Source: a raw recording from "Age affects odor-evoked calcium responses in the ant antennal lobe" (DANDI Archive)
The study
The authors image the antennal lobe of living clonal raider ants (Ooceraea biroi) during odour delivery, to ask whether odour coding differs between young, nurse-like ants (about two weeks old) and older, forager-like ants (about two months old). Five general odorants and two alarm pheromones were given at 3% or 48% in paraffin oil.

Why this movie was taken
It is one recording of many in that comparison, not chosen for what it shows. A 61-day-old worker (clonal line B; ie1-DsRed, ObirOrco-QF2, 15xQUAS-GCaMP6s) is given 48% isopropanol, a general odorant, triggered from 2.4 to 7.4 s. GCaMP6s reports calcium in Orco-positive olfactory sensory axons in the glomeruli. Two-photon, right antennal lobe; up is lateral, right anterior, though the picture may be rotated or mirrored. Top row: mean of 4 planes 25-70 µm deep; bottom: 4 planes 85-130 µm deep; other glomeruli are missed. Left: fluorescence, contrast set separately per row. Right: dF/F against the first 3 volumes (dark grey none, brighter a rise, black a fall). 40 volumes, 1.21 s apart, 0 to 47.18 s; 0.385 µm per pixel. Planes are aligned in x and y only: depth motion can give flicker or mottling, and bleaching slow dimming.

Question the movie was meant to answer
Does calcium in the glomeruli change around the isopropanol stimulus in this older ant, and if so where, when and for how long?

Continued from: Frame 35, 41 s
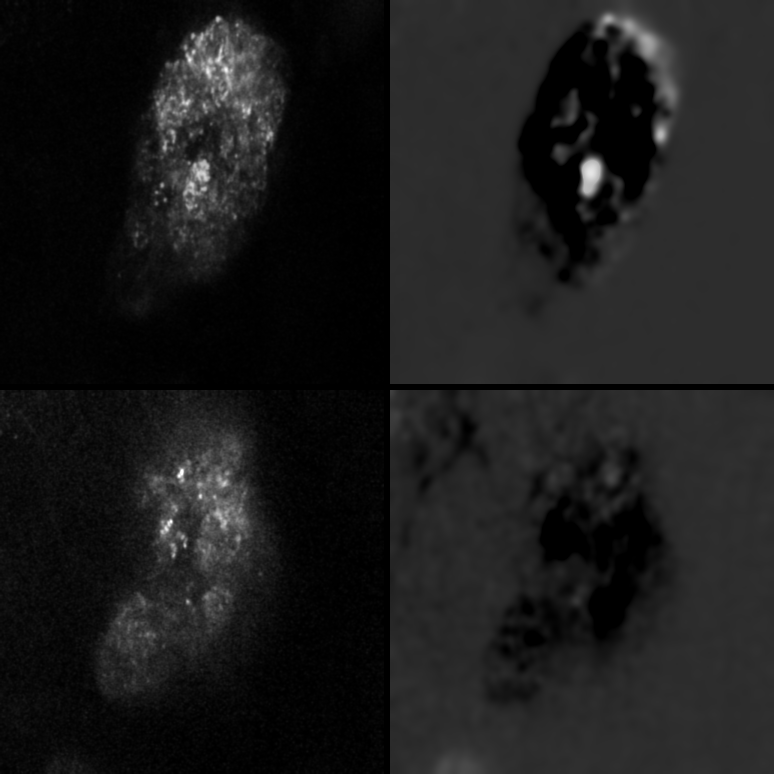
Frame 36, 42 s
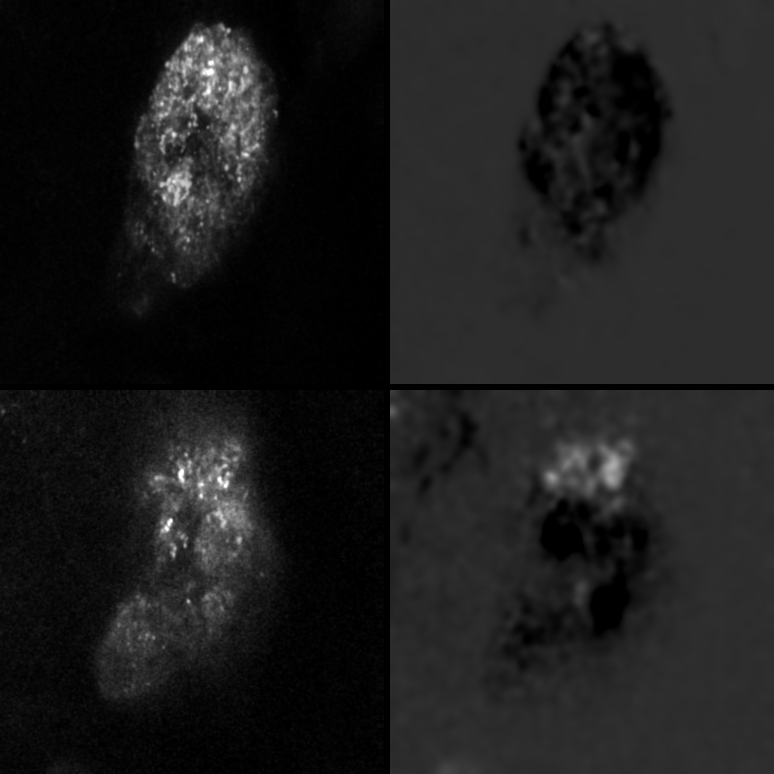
The third jerk is over about 35 s after the odour trigger ended, but the lobe settles back at a shifted depth. The shallow neuropil returns to its resting outline with its granules restored, and the strong spot left by the displaced terminal cluster vanishes. The deep glomeruli stay where they were at 41 s. Shallow recovery one volume after deep fits a single brief pull split by scan order.

GCaMP6s in the deep lateral neuropil rises sharply without sideways movement, but coarse granular terminals appear there as in the earlier depth excursions, while the bright spots and compact glomerulus remain more than 30% below baseline. Shallower tissue has probably entered these planes. The coupling is loose, since the anterior neighbours partly recover as the patch brightens, so tilt or a little spontaneous firing could contribute. The medial lobule stays modestly dim, and nothing here supports a delayed isopropanol response.

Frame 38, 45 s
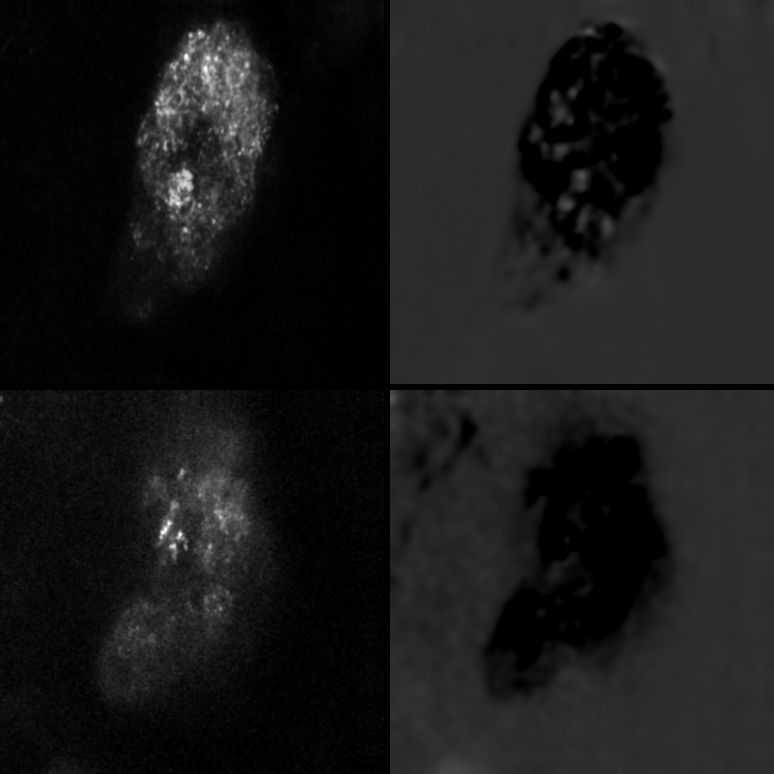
The brain moves a fourth time, about 37 s after the odour trigger ended. With onsets near 30, 35, 40 and 45 s, the roughly 5 s rhythm is now well supported, as expected from a repeating muscle contraction, though which muscle remains unknown. At 44 s the deep lateral excess fades with its granular terminals, while the bright spots and compact glomerulus stay below baseline; such loose coupling suggests tilt, though some calcium clearance could contribute.

By 45 s GCaMP6s falls across both depths while the lobe's outline barely shifts. The shallow dim core widens, granules rearrange, and the deep lateral terminals vanish while the bright spots stay visible nearly in place, so the tissue has mainly tilted or changed depth. Shallow neuropil looked similar at 40 s, so this volume may catch the start of the jerk, before the sideways pull. Uniform inhibition would not rearrange granules; calcium is again unreadable.

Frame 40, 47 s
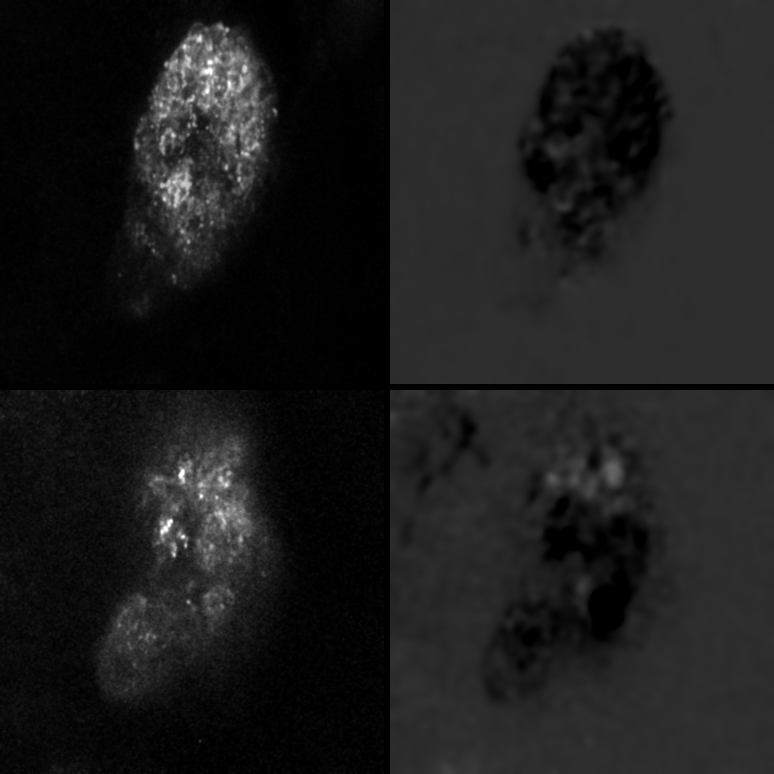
The lobe recovers from its fourth movement without being dragged anteriorly, about 40 s after the odour trigger ended. This corrects my 45 s suggestion that a sideways pull would follow: this event was mainly a depth change or tilt, perhaps a weaker contraction. Deep terminals regain granules by 46 s while the shallow neuropil stays dark; by 47 s the shallow core has narrowed and its granules return. Scan order could explain the lag, if deep planes are imaged later in each volume.

The deep lateral patch returns to about baseline, but the shallow neuropil and medial lobule remain about 20% below it and the compact glomerulus about 40% below. Depth offset and bleaching probably explain most of this; some local calcium fall in the compact glomerulus cannot be excluded.

Overall, the clearest odour-timed calcium rise was in the fibres outside the lobe. The deep lateral patch probably held a weak response during and just after the odour, mixed with motion. No other sampled glomerulus responded clearly, so strong, widespread recruitment is unlikely, but unsampled glomeruli may respond. One ant cannot show an age effect.

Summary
Olfactory sensory neurons sharing a receptor generally converge on one glomerulus, so an odour should raise terminal calcium in a reproducible set of glomeruli. GCaMP6s reports this sensory input here. At 0 s the lobe is at rest, its shallow neuropil densely granular and its deeper terminals grouped into a compact glomerulus, a large medial lobule and very bright spots. At 5 s, during the odour (2.4-7.4 s), thin fibres outside the lobe brighten two- to threefold, then fade to baseline by about 14 s. The deep lateral neuropil brightens weakly at 4 to 5 s, jumps at 6 s and reaches about 60% at 8 s, while mottling and dimming elsewhere show the brain moving in depth. That patch dips at 10 s, fluctuates, and rises again to a similar level at 24 s as coarse granular terminals fill it and the neighbouring bright spots fade, then falls by 25 s. The brain jerks 5-10 µm anteriorly near 30, 35 and 40 s, recovering its position within two to three volumes each time. A fourth event at 45 s is mainly tilt or depth change. By 47 s the lobe is back in place sideways, but mostly about 20% dimmer, and the compact glomerulus about 40% dimmer.

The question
Partly answered. Calcium does change around the stimulus, most clearly in fibres outside the lobe, starting at 5 s and lasting about 9 s. They brighten in place before the main depth shift and stay bright at 10 s, when the lobe briefly moves back, so focus alone does not explain them. Within the lobe, the deep lateral neuropil is the only candidate. Much of its rise is depth motion, since a similar level returns at 24 s with rearranged anatomy and matched losses. Yet at 8 s it is just as bright while the rest of the lobe is displaced less, and allowing for the depth change leaves a rise of roughly 20-30% that is gone by about 15 s. In a second isopropanol recording from this ant, lateral terminals rise at a similar place from about 5 s and fade over the next ten seconds, which supports a weak response; I hold this with moderate-to-low confidence. The medial lobule and compact glomerulus show no odour-timed rise, so strong, widespread recruitment is unlikely. Unsampled glomeruli may respond, and one ant cannot show an age effect.

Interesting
1. The fibres outside the lobe respond more clearly than any glomerulus. Similar fibres brighten in the second recording from this ant and in another older ant given isopropanol. Their calcium rise is fairly certain, their identity unknown. In mosquitoes, Orco neurons of the proboscis bypass the antennal lobe for the suboesophageal zone (PMC5063964), so they need not supply glomeruli; air flow rather than odour could also drive them. Tracing them, with solvent-only puffs, would test both.

2. The brain moves at roughly 5 s intervals late in the recording. Repeated foregut, antennal or mouthpart contraction could cause this. I am confident of the movement, moderately of the rhythm (four events, the last different), and unsure of the muscle. Longer recordings without odour, with simultaneous video of the head and antennae, would test it.

3. The compact glomerulus stays about 40% below baseline at 41-47 s, twice the loss of its neighbours. Tilt is most likely; a local fall in sensory calcium, perhaps from lower spontaneous firing or presynaptic inhibition, is a low-confidence alternative. Three-dimensional registration with a calcium-insensitive marker in the same axons would separate them.

